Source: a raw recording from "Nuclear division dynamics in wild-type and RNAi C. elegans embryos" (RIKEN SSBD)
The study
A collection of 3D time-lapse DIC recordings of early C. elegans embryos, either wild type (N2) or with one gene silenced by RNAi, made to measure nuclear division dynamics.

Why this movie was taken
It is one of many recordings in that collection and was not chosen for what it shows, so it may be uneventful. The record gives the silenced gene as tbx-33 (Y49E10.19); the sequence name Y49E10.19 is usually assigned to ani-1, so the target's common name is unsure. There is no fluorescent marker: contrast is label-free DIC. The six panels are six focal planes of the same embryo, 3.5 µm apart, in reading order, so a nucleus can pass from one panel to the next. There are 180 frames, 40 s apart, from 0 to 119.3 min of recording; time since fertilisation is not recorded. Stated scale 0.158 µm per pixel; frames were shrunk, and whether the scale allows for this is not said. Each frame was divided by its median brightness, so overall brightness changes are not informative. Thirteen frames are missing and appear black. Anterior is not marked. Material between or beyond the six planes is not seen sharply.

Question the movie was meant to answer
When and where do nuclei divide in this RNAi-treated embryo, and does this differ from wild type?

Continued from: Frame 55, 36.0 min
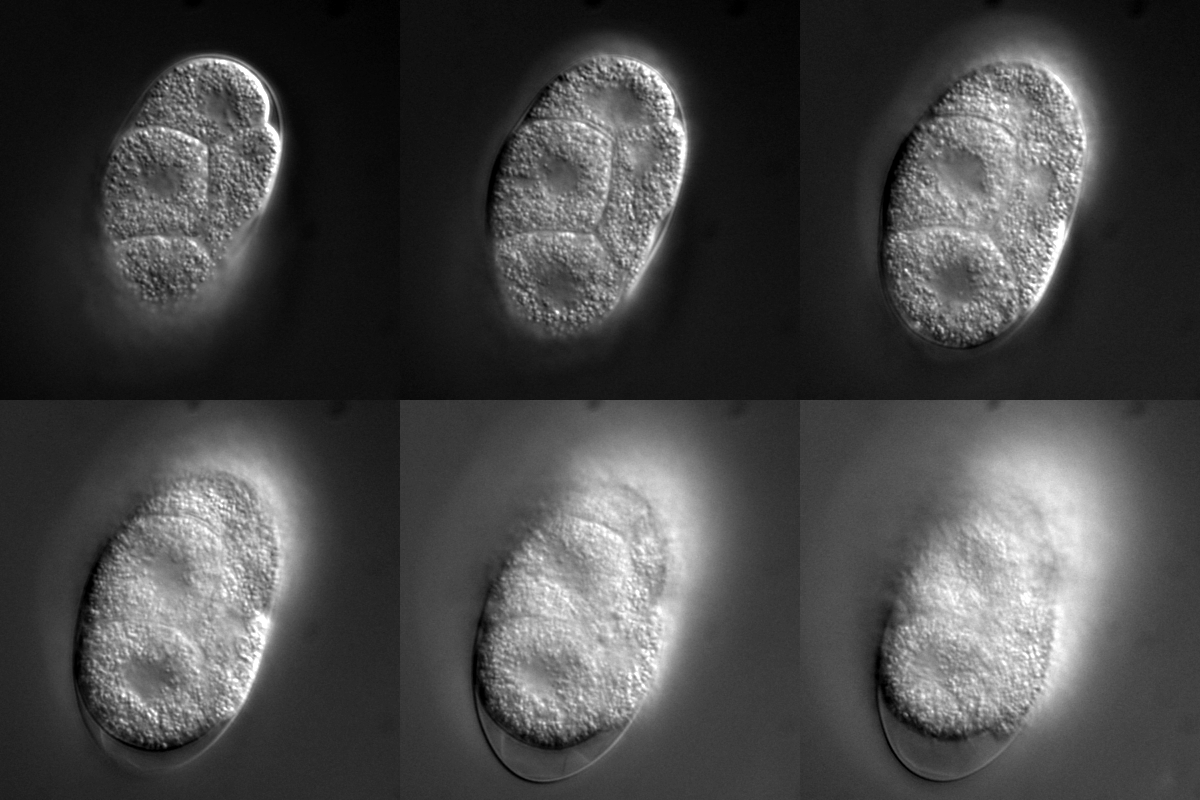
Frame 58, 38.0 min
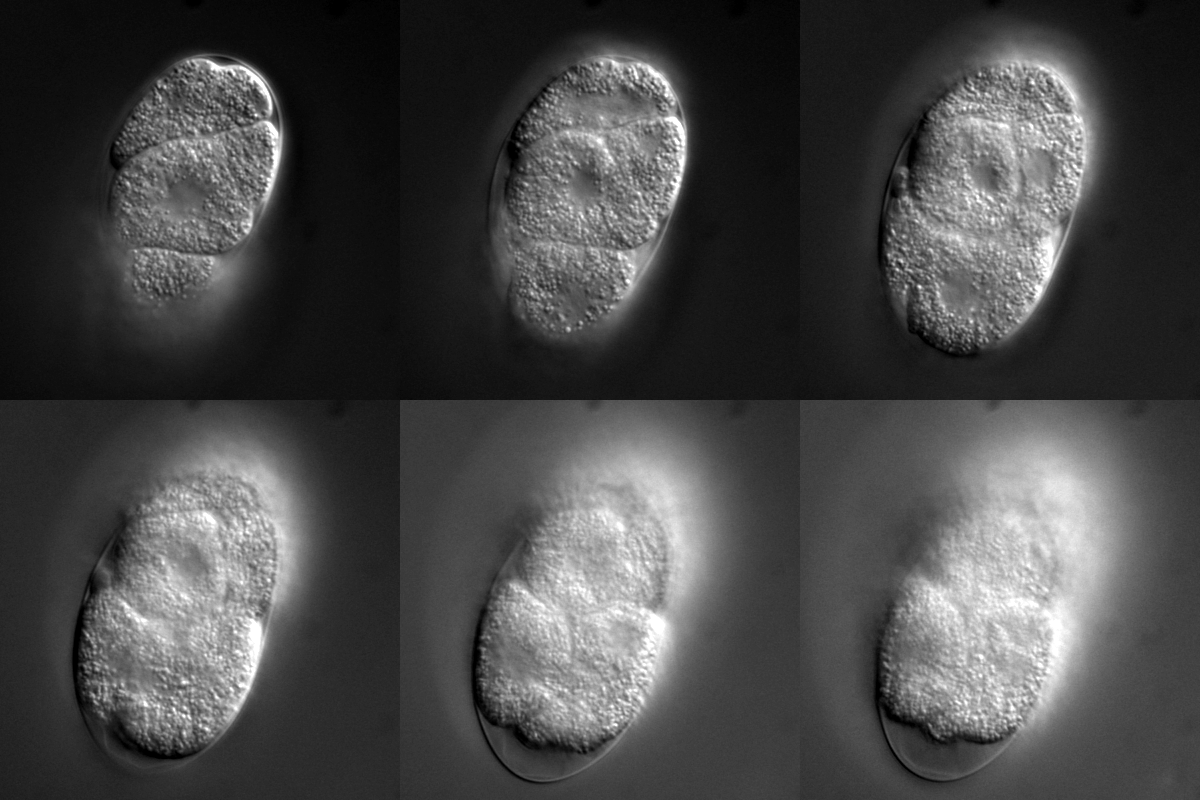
The embryo changes shape strongly as its cells pass through mitosis, with EMS ahead. By 38.0 min EMS has left two separate granule-poor areas: one beside P2 along the flank, probably E, and one in a rounded cell beyond the notch in the deepest planes, probably MS. ABa and ABp follow: their end-on clear zones shrink at 36.7–37.3 min as anaphase would predict. ABa then develops lobed margins and an outlined deep daughter at 38.0 min, about 20 min after AB's own furrow, against 13–15 min in two wild-type embryos. ABp shows no furrow edge-on, as expected if its spindle points through the planes. P2 is now in mitosis too, with a horizontally stretched clear zone.

The P2–EMS partition is visible again at 38.0 min, meeting the surface at the old notch. This supports a membrane that had been tilted out of view.

The contact between ABp and EMS vanishes from the two shallowest planes by 37.3–38.0 min but persists deeper, so ABp is probably spreading over its neighbour as it divides. Cortical contraction could explain the small blebs and withdrawal from the shell, but does not establish anillin loss.

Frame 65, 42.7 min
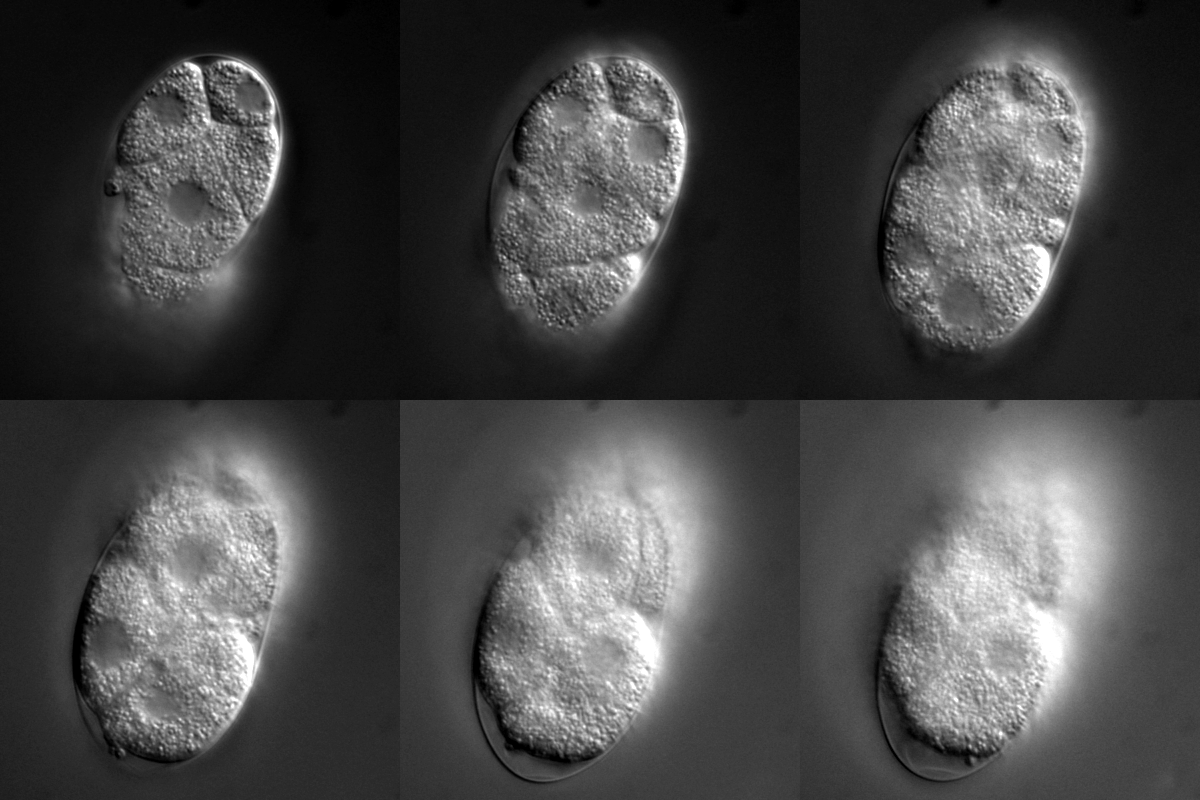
The embryo has passed through its next round of mitoses and reached eight cells: through the six planes there are eight separate round, granule-poor nuclei at 42.7 min. P2's elongated spindle zone of 38.0 min has been followed, by 40.0 min, by a deep cleft cutting off a small end cell, P3, from a larger sister, C. C's nucleus shows by 41.3 min and P3's is distinct by 42.7 min. P2 therefore divided last, about 20 min after P1's furrow and normal for wild type, but EMS had divided before the AB pair.

The rounded central cell now has one nucleus in shallow planes and another below it, fitting an end-on spindle and ABp's left–right division. ABa's daughters lie at the deep end, one shallower at the tip and one deeper along the flank. EMS's daughters lie along the other flank, E beside P3 and MS deeper, away from P3. The P lineage thus occupies the shallow end, which is posterior, and the deep end is anterior.

Most surfaces flatten by 42.7 min, probably from cortical relaxation; the C–ABp boundary fades, leaving its integrity unresolved.

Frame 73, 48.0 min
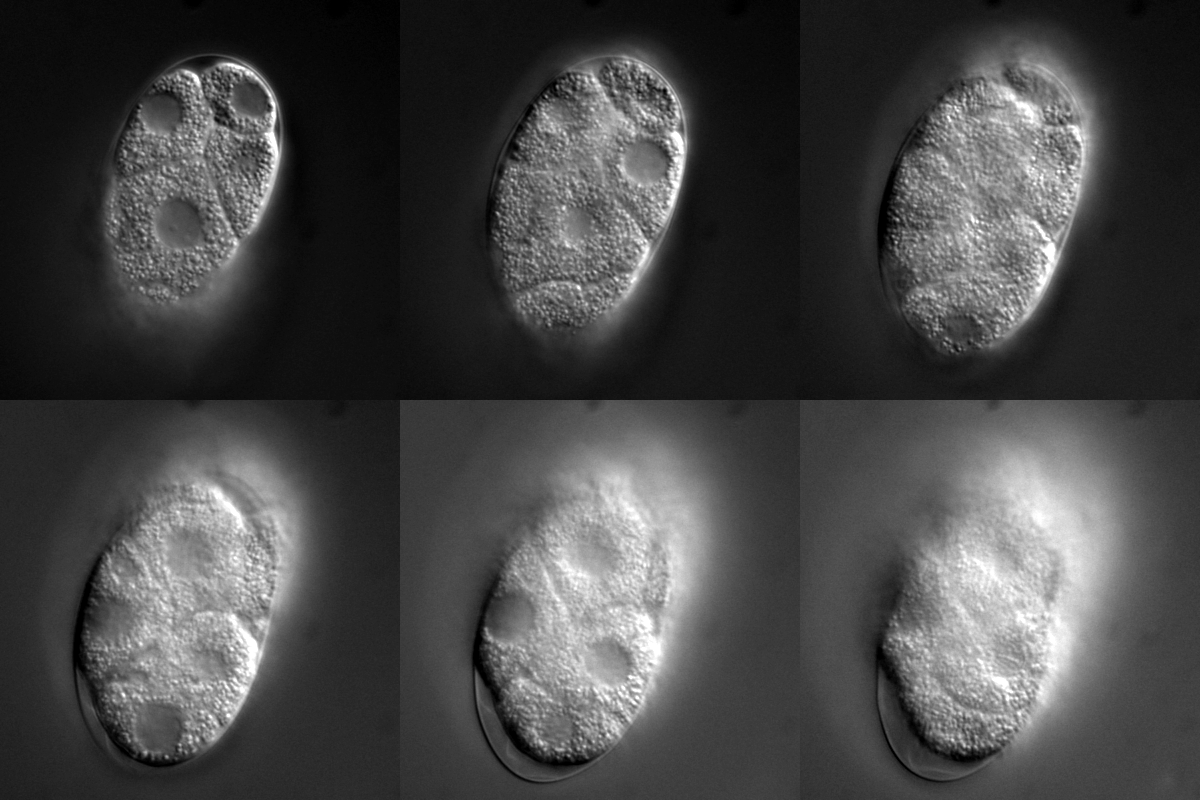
The embryo remains in interphase at about eight cells: no nucleus shows envelope breakdown and no furrow forms. Most nuclei grow and sharpen, especially those of P3, C, E and the shallow ABp daughter, as expected with nuclear import and DNA replication.

Nuclei also shift. The front-end ABa daughter's nucleus sinks by about 47.3 min, as does the cell shrinking in the shallower planes; the MS nucleus, deep along E's flank, rises and that of the other ABa daughter, on the opposite flank, sinks. These opposed movements could reflect cell sliding or a slight roll of the embryo. The neighbours keep their wild-type-like order: E beside P3, MS ahead of it, ABa's daughters in front and ABp's between.

The opposite-flank cell domes until about 45.3 min, then flattens, and the surface bleb disappears, probably as cortical tension relaxes. The E–ABp boundary becomes clear by 44.7 min, but no membrane is convincing between the C and ABp-daughter nuclei. Whether they share cytoplasm or a tilted membrane is hidden remains unresolved.

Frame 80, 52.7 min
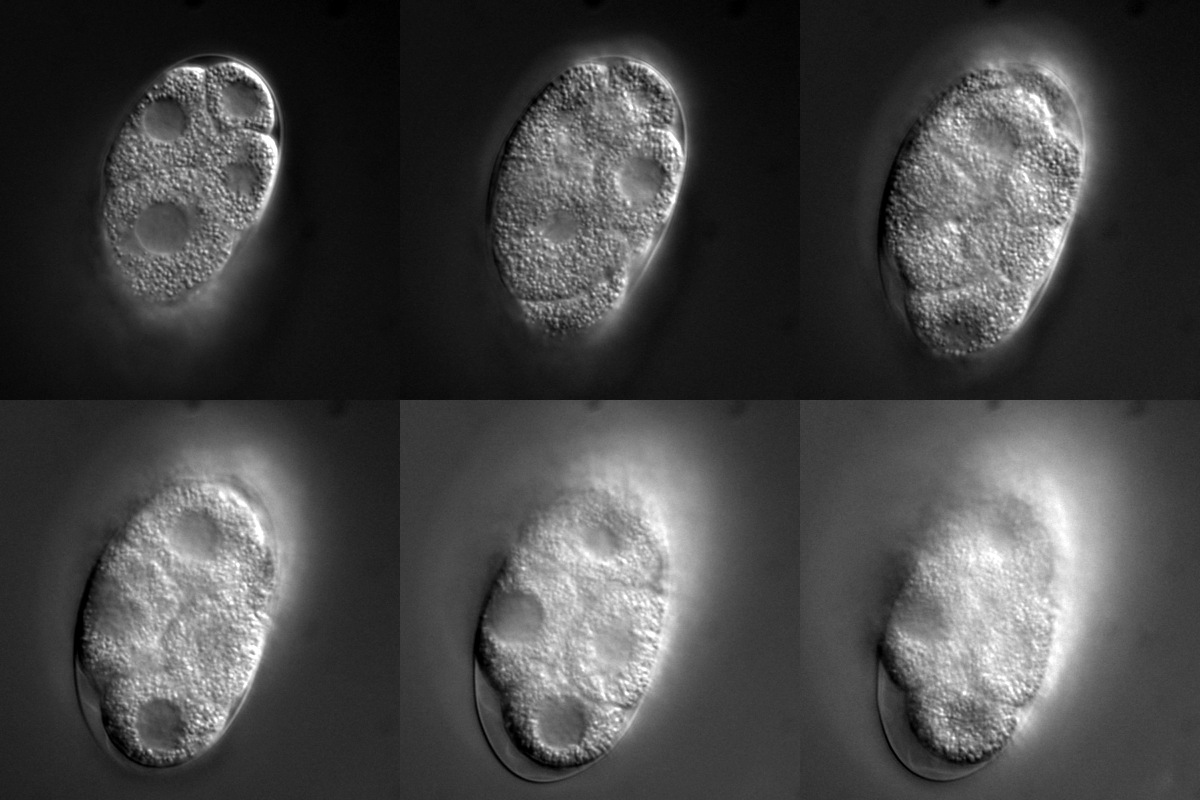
The embryo is reaching the end of its eight-cell interphase, and MS is the first cell to enter mitosis. Its deep nucleus fades between 52.0 and 52.7 min and gives way to a larger, paler zone reaching into the next plane, as expected of envelope breakdown. MS can be followed back to EMS, so its lead probably carries forward the slow AB cycle of the four-cell stage; in wild type the AB cells go first. The shallow ABp daughter's nucleus has grown large, and those of both ABa daughters are also large and sharp.

Cell shapes change too, mostly after 49.3 min. E rounds up, its nucleus moves into the shallowest plane, and a deep notch separates it from P3. The front ABa daughter becomes more set off by a constriction where it meets its neighbours; since its nucleus is intact, this is more likely premitotic cortical tension than a furrow. The other ABa daughter's nucleus moves outward and deeper, while that of the deep ABp daughter rises, perhaps through cell sliding.

No membrane is convincing between the C and ABp-daughter nuclei; the coming mitosis may show whether they share cytoplasm.

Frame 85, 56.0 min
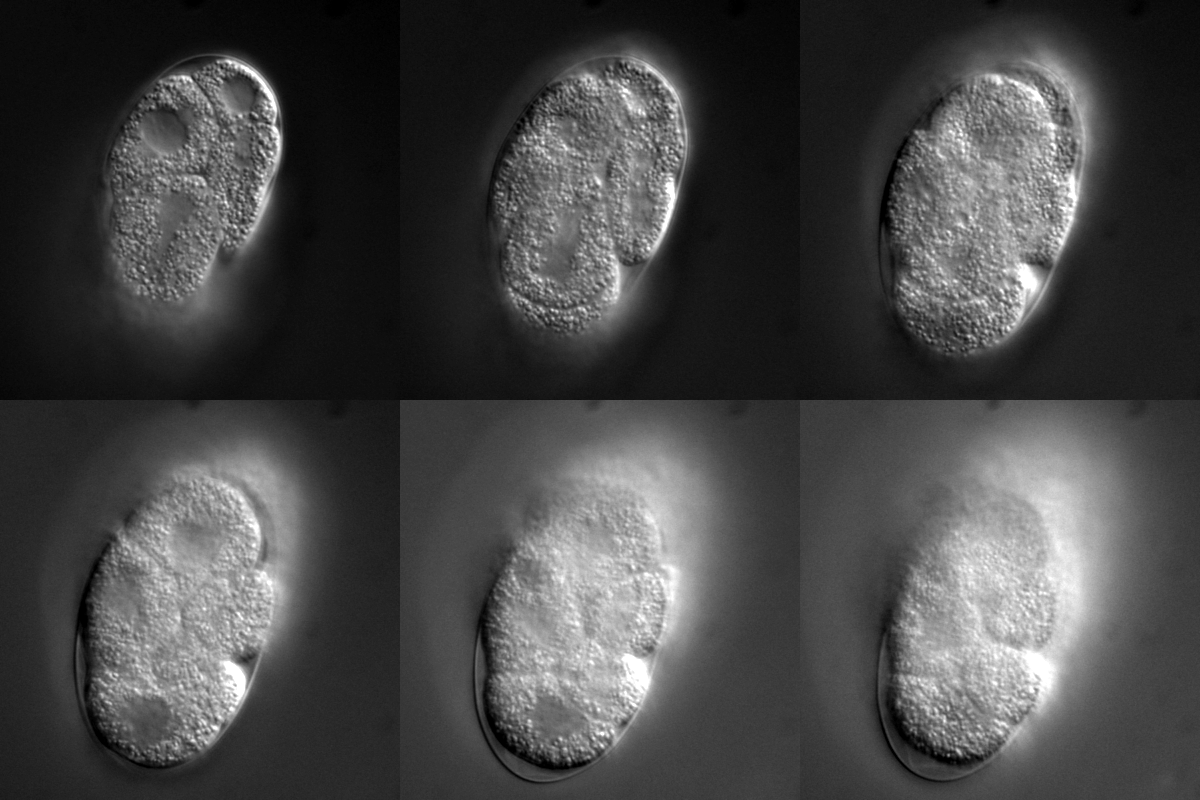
The eight-cell interphase has ended, and MS, E and the AB cells enter mitosis in overlapping order, with MS first. MS's clear zone stretches and disperses by about 53–54 min. E, the shallow ABp daughter and the deeper ABa daughter lose their sharp outlines between 53.3 and 55.3 min. Elongated granule-poor spindle zones then lie along the long axis in the ABp daughter and E, probably at or nearing anaphase; a rounded lobe outlined in the deep MS territory at 56.0 min may be one of its daughters. The front ABa daughter softens only at 56.0 min, and the deep ABp daughter, C and P3 remain intact.

In a wild-type embryo of this collection, all four AB cells were in or through mitosis about 8 min before MS and E. Here MS runs ahead of them, so the delay acquired by the AB cells at the four-cell stage has not been made up.

C stays in interphase beside its mitotic neighbour, and a contact now shows between them. Separate cytoplasm is therefore likelier, since shared cytoplasm usually synchronises nuclei.

E stretches forward while clefts open beside the front cell; mitotic rounding and spindle elongation probably drive this reshaping.

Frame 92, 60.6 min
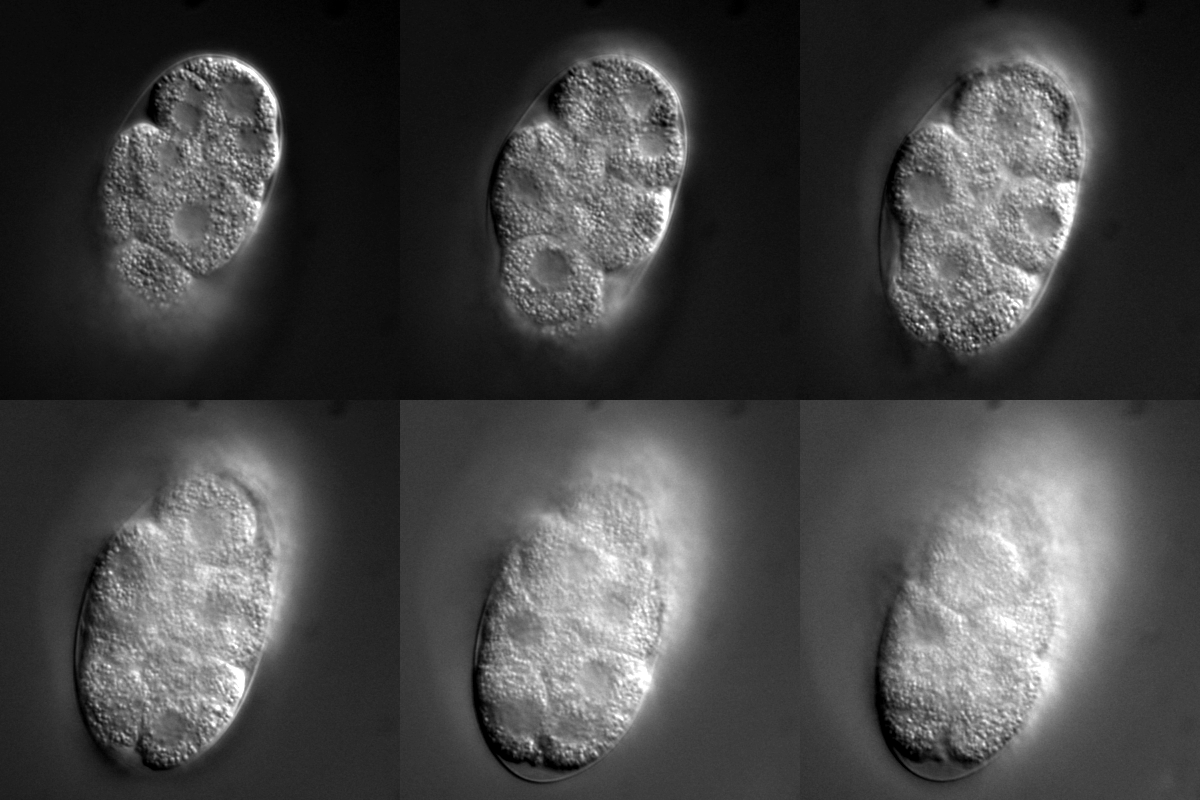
The mitotic cells complete division or nearly so, taking the embryo to about 15 cells, with only P3 clearly undivided. In E, a furrow becomes a partition by 57.3–58.7 min. The shallow ABp daughter leaves a rounded cell toward the deep end with its own nucleus by 58.7 min, and another farther back. The front ABa daughter cleaves with a notch at its tip by 58.7 min that deepens between two separate nuclei by 60.6 min.

The posterior cells divide too. The deep ABp daughter loses its nucleus at about 57 min, its clear zone stretches, and by 60.6 min separate nuclei lie in the fourth and fifth planes with a boundary between them. C's nucleus fades after 58 min, and two small nuclei lie in its place by 60.6 min, so C probably divides last of this wave, as it does in wild type. Small nuclei then grow and sharpen, as expected when envelopes re-form and import resumes.

The total fits eight AB cells, two each from MS, E and C, and P3. A cleft opens between the posterior group and its neighbour, as rounding and cortical tension remodel contacts. No clear furrow regression is visible, giving no evidence of cytokinesis failure.

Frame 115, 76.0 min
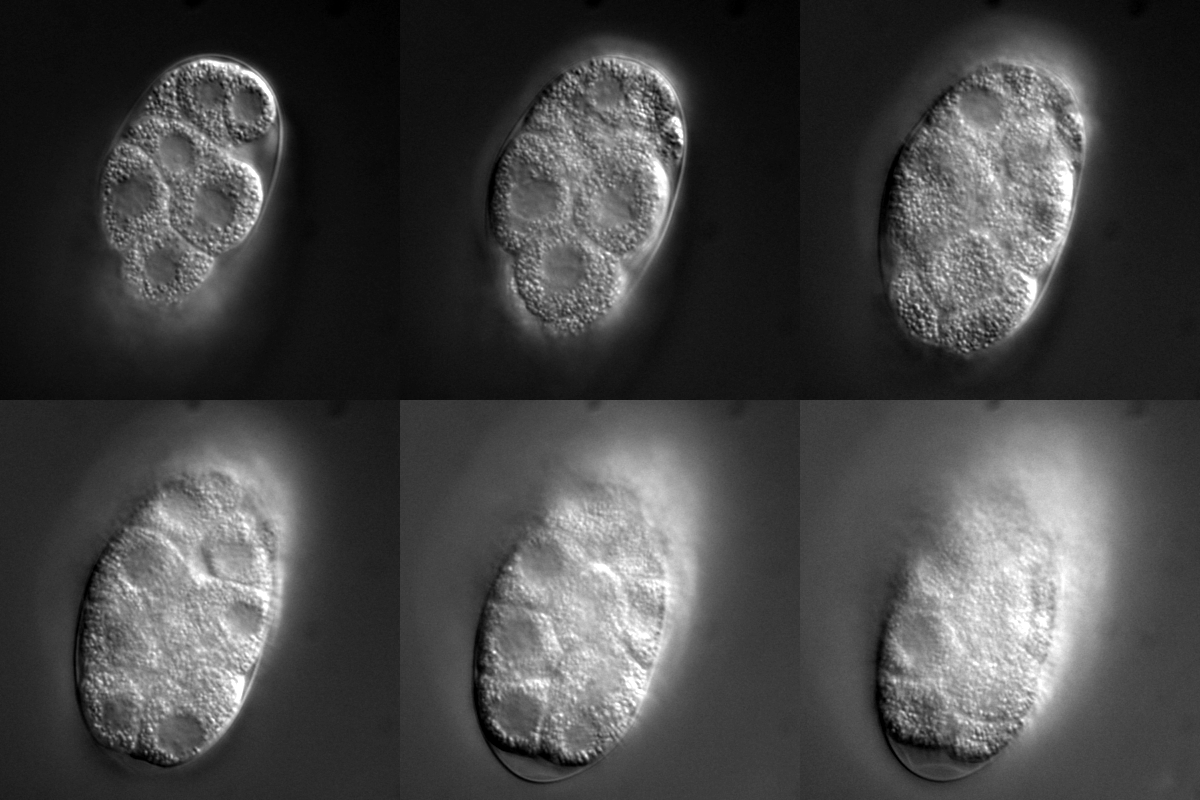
Most cells spend this interval in interphase, regrowing nuclei and repacking, while the two daughters of E begin to move inward. Their nuclei, beside the shallow-end flank, sink from the second and third planes to the fourth, one by about 67 min and the other by 72 min, a descent of up to 7 µm with little sideways drift. They stay intact, so the nucleus lost from the third plane at 66–68 min sank rather than divided. In other work Ea and Ep are the first cells to ingress in gastrulation (PMC4152275), so this may be its start, though a slight roll of the embryo could add to it.

The small nuclei of 60.6 min become large and round, consistent with import and DNA replication. A left-flank nucleus rises into the shallowest two planes. It joins the central cell and the cell next along toward the deep end, which are daughters of the shallow ABp cell rather than C and P3. From about 68 min these three round up and become sharply outlined, and a gap opens between them and the P3 pair at the shallow end.

Deeper, clefts fill and the deep surface draws back from the shell. A deep flank nucleus, probably an MS daughter's, vanishes at about 75 min and may be entering mitosis.

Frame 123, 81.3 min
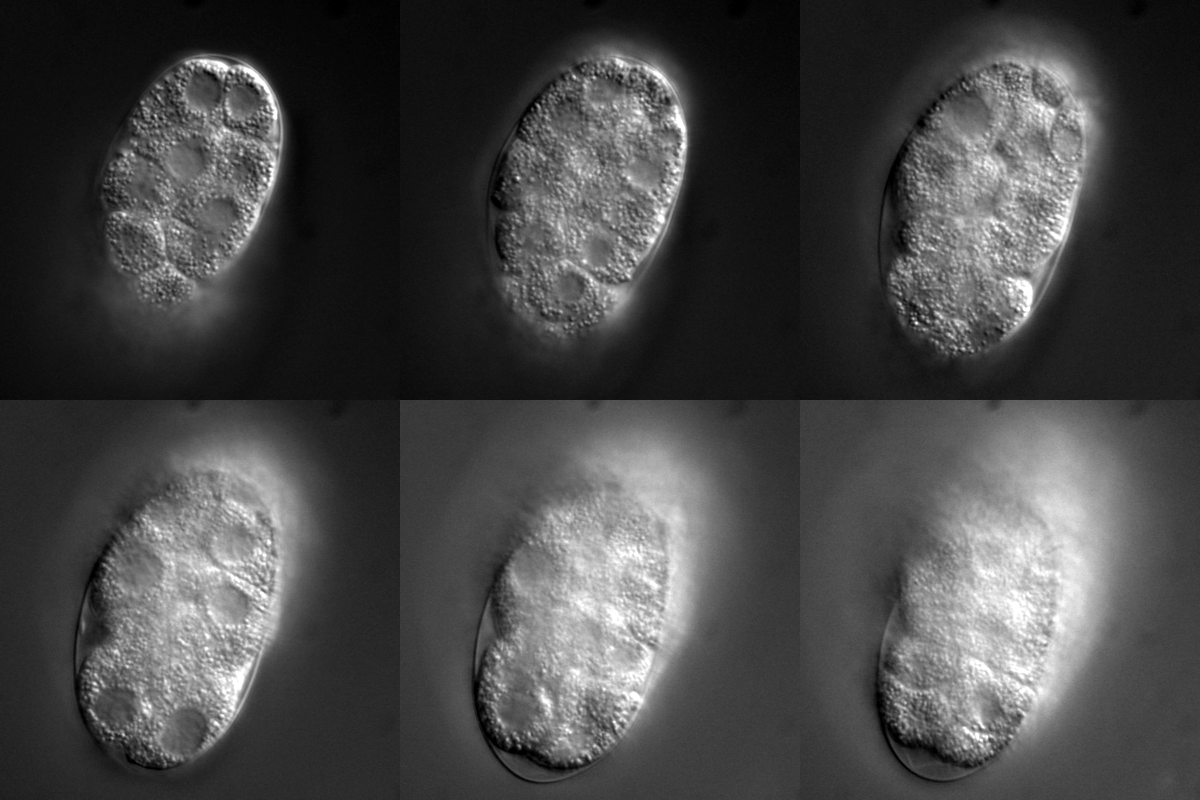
Three large shallow cells go through mitosis within about 3 min, starting toward the deep end. The cell nearest that end, previously labelled P3, has a ragged nucleus by 76.6 min, a stretched clear zone at 78.0 min and small daughter nuclei by about 79 min. The central cell, previously labelled C, loses its nucleus by 78.0 min, and the left-flank cell follows by about 80 min. All three belong to the AB lineage, dividing about 22 min after their previous mitosis. Small nuclei reappear by 81.3 min as envelopes re-form. The daughters spread and the gap beside the shallow-end pair fills, as expected when mitotic cortical tension relaxes.

The real P3, at the shallow end, stays in interphase, as its slower wild-type clock predicts. The two E-daughter nuclei also stay intact, deep beside the flank. The two nuclei at the deep end stay round. A deep flank nucleus fades by about 79–80 min while that flank withdraws from the shell; its cell is probably entering mitosis in the same wave. No furrow visibly regresses, so cytokinesis failure is still unsupported.

